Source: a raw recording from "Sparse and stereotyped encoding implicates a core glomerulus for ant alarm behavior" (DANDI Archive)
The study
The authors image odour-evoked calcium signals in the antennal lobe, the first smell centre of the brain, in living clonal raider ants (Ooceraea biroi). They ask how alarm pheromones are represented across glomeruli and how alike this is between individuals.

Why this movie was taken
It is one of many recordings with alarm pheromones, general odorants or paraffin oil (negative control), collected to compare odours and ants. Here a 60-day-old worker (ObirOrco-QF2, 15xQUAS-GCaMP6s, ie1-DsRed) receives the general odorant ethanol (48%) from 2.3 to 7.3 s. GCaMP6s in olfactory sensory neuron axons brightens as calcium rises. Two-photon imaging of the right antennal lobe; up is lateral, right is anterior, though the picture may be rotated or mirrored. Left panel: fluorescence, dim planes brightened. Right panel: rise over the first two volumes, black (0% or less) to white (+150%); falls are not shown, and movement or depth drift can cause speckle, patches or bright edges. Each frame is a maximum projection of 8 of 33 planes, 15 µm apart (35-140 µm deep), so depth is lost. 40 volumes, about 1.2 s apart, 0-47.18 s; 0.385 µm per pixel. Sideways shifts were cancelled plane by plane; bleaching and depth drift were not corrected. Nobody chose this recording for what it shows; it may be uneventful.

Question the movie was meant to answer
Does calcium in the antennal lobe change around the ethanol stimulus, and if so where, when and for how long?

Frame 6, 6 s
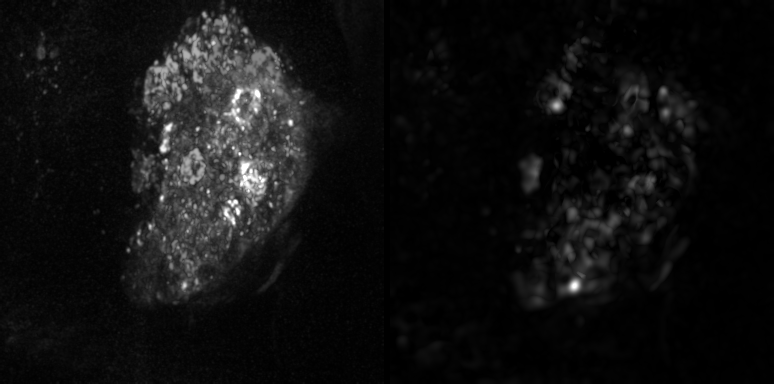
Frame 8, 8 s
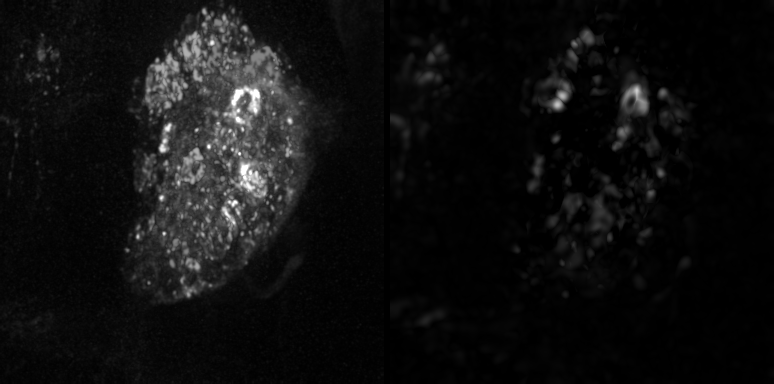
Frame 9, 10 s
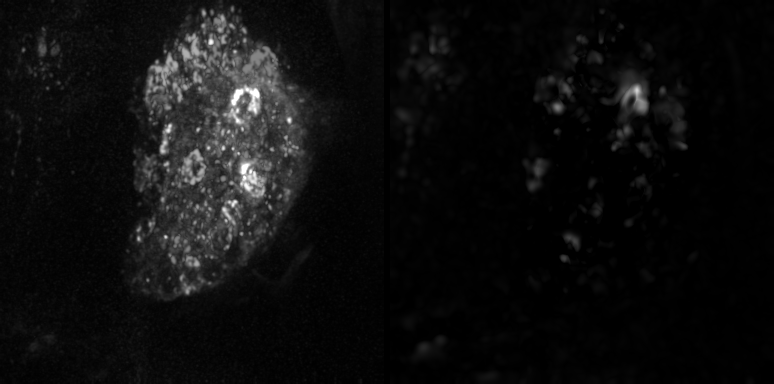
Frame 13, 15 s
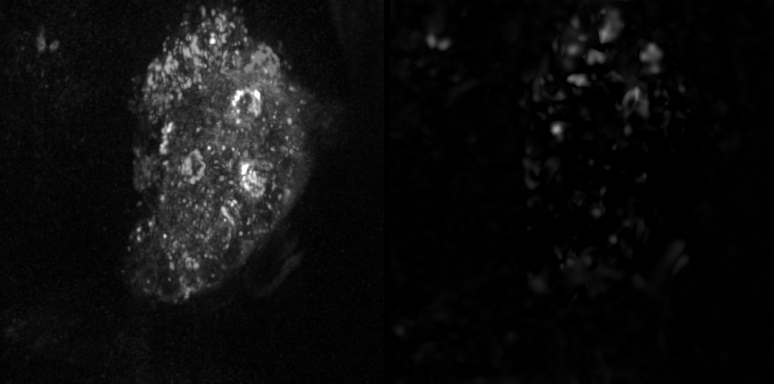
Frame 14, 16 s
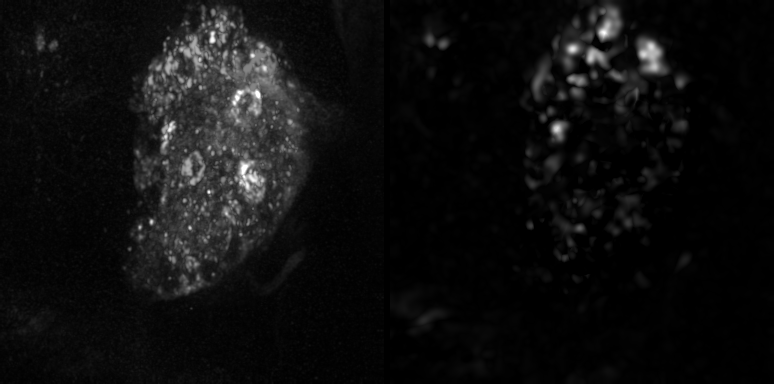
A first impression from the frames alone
One ring-shaped glomerulus rises during ethanol, peaks just after offset and fades smoothly. Seen: the ring brightens in steps from about 5 s, is about 25% above its start near 8 s and fades to near its start by about 16 s. The tissue just around it changes little to about 12 s, and the ring does not follow the 12-15 s swings of the lateral clumps. Known: Orco sensory neurons load calcium into their terminals when firing, and GCaMP6s reports it slowly. Inference: one receptor class is driven by ethanol, with the late peak set by vapour clearance and indicator lag. The ring is faint and broken at 0 s and crisp at 6-10 s, so some focus change may contribute.

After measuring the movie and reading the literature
Ethanol smell probably lights up one ant glomerulus
In one ethanol trial in one ant, a ring-shaped smell-processing unit in the brain brightened and peaked about a second after the odour ended; the same unit rose weakly in the ant's second trial, but there tissue movement in depth could explain it.

Each glomerulus gathers axons of sensory neurons expected to share a receptor (established knowledge), so its brightening during an odour reports one input channel. In this ethanol trial a ring-shaped glomerulus in the lateral-anterior lobe is flat for four volumes, rises from 4.8 s, peaks at 1.30 at 8.5 s, about 1.2 s after nominal offset, and is at 0.97 by 15.7 s; its annulus never exceeds 1.06. Saturation means the true rise is larger.

Three needed tests are missing or failed. Per-plane 3D registration cannot be run on projections. The paraffin trial cannot serve as control, because the ring is not found in it; moreover the displaced zone there holds that movie's strongest tile, although small (0.084 against 0.331). And the ant's second ethanol trial, where the ring is found by template and rises to 1.14 while its annulus falls to 0.92, does not pass the depth-controlled test (rank 8 of 29 windows), because the whole lobe changes depth in the same frames. The rise is thus seen in 2 of 2 trials of one ant and is depth-controlled in 1 of 2.

Could the projection have made it? Planes are 15 um apart, so a small depth shift can swap which part of a glomerulus is sampled; the ring's pattern does change (correlation 0.74). Against this as the main cause in the main movie: two other glomeruli keep 0.96-0.98; frames with best-matching surroundings have a ring of 0.81-1.03 against 1.28-1.36; the residual is first of 166 tiles; and frames 5-14 rank 1 of 29 windows, z 16.3. A contribution remains likely.

The reader's 'one glomerulus' is too narrow. A lateral cluster rises to 1.31 in both ethanol trials, ranking 2 and 3 of 29 windows, and 26 in paraffin. A glomerulus at (253,175) reaches 1.19 and a patch at (145,172) 1.50. Of two other ants, one has a medial ring passing the test and one does not; neither is shown to be the same glomerulus.

Best explanation: a response evoked by the ethanol stimulus in this trial (about 0.80). Seen: the timed local brightening. Untested: receptor class, ethanol specificity, and why it peaks late. The late peak is ordinary: the nearest paper, PMC11265976, uses frames 9-14 as peak and says ethanol evoked robust responses in the source study. The source paper could not be read. What is left as new is only which ring responded in one ant.

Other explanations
1) Local focus or depth change in a projection of planes 15 um apart: about 0.12 as main cause in the main movie, and the likeliest alternative in the second trial. For: ring broken at start; pattern correlation 0.74; in the second trial another glomerulus' pattern drops to 0.73 in the response frames and returns to 0.98, and the whole lobe does likewise. Against in the main movie: two other glomeruli keep 0.96-0.98; window rank 1 of 29; matched-frame test. 2) Airflow, valve or solvent response: about 0.05; untested for this ring, since paraffin does not show it. In paraffin the displaced search zone contains the strongest tile of that movie (0.084, against 0.331 for the main ring), with window z 2.9-3.2, rank 3 of 29, although raw brightness there only falls. 3) Spontaneous activity: about 0.03; a rise in the same window twice argues weakly against it. 4) Display scaling or saturation: does not create the rise; it compresses it.

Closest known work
Nearest: PMC11265976 (opened). Same: species, line, indicator, 5 s of 48% ethanol, 60-61-day ants as one cohort; it counts ethanol-activated glomeruli (Fig. S3C cited in text) and uses frames 1-5 as pre-response and 9-14 as peak, so a peak after nominal offset is routine. Differs: it reports no ethanol response in its six alarm glomeruli and identifies no ethanol glomerulus in the text read. Left as new: only which ring responds in this ant. PMC2841603 (opened): Camponotus projection neurons; slow return after offset and some peaks several hundred ms after it; other cells, species and odours. PMC5960692 (opened): Drosophila sensory axons, prolonged and off responses. PMC13733831 (abstract only): spontaneous activity in ant pupae.

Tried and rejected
Focus as the sole cause in the main movie: disfavoured, not excluded. 'Repeats in the second trial' as independent proof: withdrawn, rank 8 of 29. 'Absent in paraffin': withdrawn, ring not found. 'Repeats in both other ants': withdrawn; one ant has contrast 0.095 and rank 2 of 29, the other 0.004 and rank 22 of 29. 'Only one responder': rejected; the lateral cluster at (166,90) ranks 2 and 3 of 29 in the two ethanol trials and 26 of 29 in paraffin, though depth change in the second trial and mismatch in paraffin weaken that too. Undershoot: confounded with bleaching and drift.

